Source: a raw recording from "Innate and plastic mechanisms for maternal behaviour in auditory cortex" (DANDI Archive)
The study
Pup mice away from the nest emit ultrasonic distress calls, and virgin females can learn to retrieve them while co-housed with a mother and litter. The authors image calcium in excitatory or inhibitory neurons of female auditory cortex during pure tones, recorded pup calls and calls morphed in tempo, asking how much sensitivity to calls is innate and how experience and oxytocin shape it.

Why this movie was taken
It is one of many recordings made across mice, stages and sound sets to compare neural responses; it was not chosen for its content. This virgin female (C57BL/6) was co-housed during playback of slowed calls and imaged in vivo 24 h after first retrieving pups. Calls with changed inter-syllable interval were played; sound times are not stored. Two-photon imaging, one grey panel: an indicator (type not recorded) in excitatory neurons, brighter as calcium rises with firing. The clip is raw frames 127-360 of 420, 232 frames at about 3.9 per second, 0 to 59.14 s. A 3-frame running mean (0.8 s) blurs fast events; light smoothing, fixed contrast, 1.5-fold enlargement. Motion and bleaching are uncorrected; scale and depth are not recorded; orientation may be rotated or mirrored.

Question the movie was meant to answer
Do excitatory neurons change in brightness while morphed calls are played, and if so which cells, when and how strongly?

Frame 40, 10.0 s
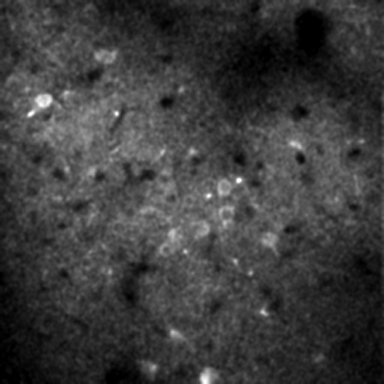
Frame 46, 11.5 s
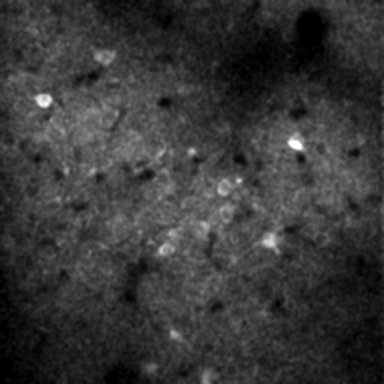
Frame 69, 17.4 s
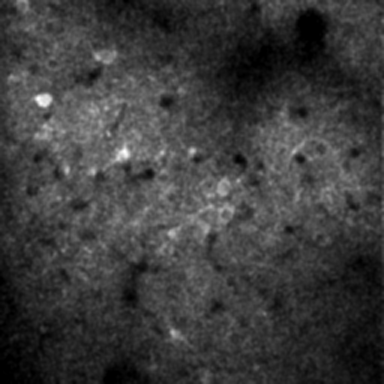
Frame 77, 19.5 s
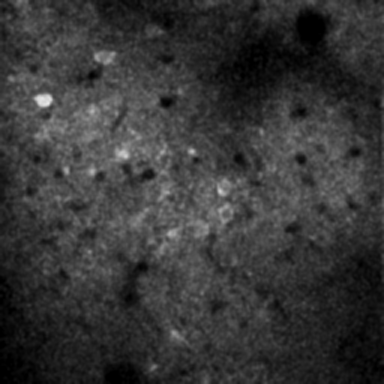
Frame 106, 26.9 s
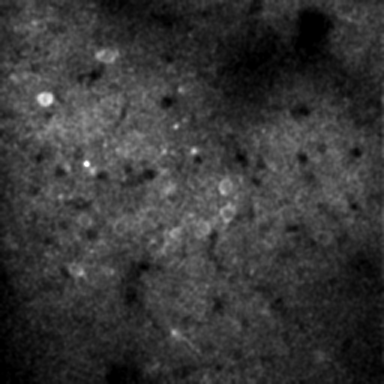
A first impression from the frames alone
Two separated sites co-activate repeatedly in slots about 10 s apart. Both sites rise near 11, 31, 41 and 52 s, and both were moderately raised in the first two seconds. Most other cells show no such repetition. The notes give a correlation of 0.88, with a similar pair pattern in another call recording of the same field. Inference: a repeating sound cycle, a slow network rhythm or a shared assembly could cause this. Sound times are missing, so evoked activity cannot be separated from spontaneous activity.

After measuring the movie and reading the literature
Two cortex cells fire together every ten seconds
Two separated sites in a mouse's hearing cortex brighten together in 4 of 4 large events here, and in another call recording they follow a near-exact 10.24 s beat; repeated sound playback is the likeliest cause, but no sound log exists to prove it.

What cannot be tested comes first: no sound times are stored and the source Methods could not be opened, so the cause of this pattern is inferred.

What is seen is solid. An elongated body and a stubby-dendrite cell, about 100 pixels apart, share 4 of 4 large calcium events, peaking near 11.5, 31-32, 41-42 and 52-53 s. After motion correction and local background subtraction their correlation is 0.85, and it stays 0.83 without the whole-field signal. Using every third frame, to undo the running mean, leaves it unchanged; no circular shift beyond 20 frames exceeds 0.36. Only 3 of 1,040 distant pairs are as correlated. Motion does not match the events, and clipping only lowers peak heights. Averaging or excerpting therefore did not create the co-activity.

The "10 s" part needs narrowing. The pair responds in 4 of 5 complete cycles; the slot near 20 s is empty in both, and intervals vary from about 40 to 75 frames. The elongated body also has small events alone. Three more sites follow the pair, two of which may be dendrites of the stubby cell.

In the one other call movie of this field the pair correlates at 0.82. Strong onsets fall at raw frames 1562, 1601, 1641 and 1721: 4 of 6 cycles on a 40-frame (10.24 s) beat, with one weak and one nearly absent. Random placement gives P=0.0002. Such exact spacing favours a playback clock. Agreement of the present movie with that phase is only suggestive: P=0.0095 or 0.096 depending on the null.

Several measurements go against a sound clock. Onsets here lag the marks by 0-2.6 s. Cells outside the set show no beat in the second movie (p=0.39), and in this one a weak beat at a different phase. No other mouse was significant alone, and the pooled scan peaked at 20 frames. The stubby cell has a similar cadence, at another phase, during tones. File lengths fit 40 frames but also other trial lengths. I therefore put sound drive at about 0.6 for this movie and 0.75 for the second, with a slow internal rhythm the main rival.

With tones the coupling is 0.39 and vanishes (0.03) without the final shared event. That could mean call preference, but one mouse, no sound log and no baseline leave this untested.

Nearest opened work is PMC12685297, on sparse, intermingled co-tuned ensembles in auditory cortex; reliable sparse responders are also known (PMC7459331). What remains new is one instance during pup-call playback: a real but ordinary case.

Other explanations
1) Spontaneous slow rhythm (~0.1 Hz) or arousal: about 0.3 main, 0.2 in 193. For: loose latencies here, B's similar cadence with tones, no population beat in 193. Against: near-frame-exact spacing in 193; rough phase agreement between two separately started recordings; coupling survives whole-field removal.
2) Linked assembly: can coexist with shared sound drive; without any sound it is part of rival 1. For: A-E recur in 2 of 2 call movies. Wiring untested.
3) Motion, focus, neuropil, averaging or display artefact: under 0.03. Every-third-frame r is unchanged, shifts do not match, control sites K1, K2, K4 give r -0.14 to 0.10. The running mean can blur onsets by one frame but cannot join sites 100 px apart; clipping flattens peaks; the excerpt limits the count to 5-6 cycles.
4) One cell seen twice: about 0.05. A fires alone here, B alone with tones; seed maps show no joining process, but an out-of-plane link cannot be excluded.
5) Chance selection among many pairs: rejected as full account, since the same pair gives r=0.82 in 193.

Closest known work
Nearest opened: PMC12685297 (passages): sparse, spatially intermingled co-tuned ensembles in mouse auditory cortex. Same: a few separated neurons sharing sound drive. Differs: tones plus holographic stimulation, awake mice, stresses trial-to-trial change. Left as new: only this instance, during pup-call playback.
PMC7459331 (passages opened): sparse layer 2/3 cells answer a learned sound reliably while most respond weakly. Differs: trained sounds with known times.
PMC11538960 (passages opened): two-photon responses to vocal syllables and correlations among co-responding cells. Differs: developing mice, adult male syllables.
PMC8387235 (passages opened): same biological theme; no matching two-photon pair found.
PMC12715225 (not opened, abstract): ~0.1 Hz vasomotion in anaesthetised rats, a rival rhythm.
PMC7677212 (source, could not be opened).

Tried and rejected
Population clock: rejected. Folding gave no significant 40-frame beat in any single other mouse; the pooled period scan peaked at 20, not 40 (P at 40 = 0.023, 0.069 without main). ROIs outside the set: p=0.39 in 193, 0.024 in main at another phase. File-length arithmetic: fits 40n+20 but other divisors too, so dropped as proof. Phase transfer to main is significant by one null, not by the other; to tones it fails (P=0.14 and 0.25). Marks were first drawn at 0 mod 40, then 20 mod 40; numbers use absolute raw frame. Noise correlation not attempted: too few trials, sound identity unknown.

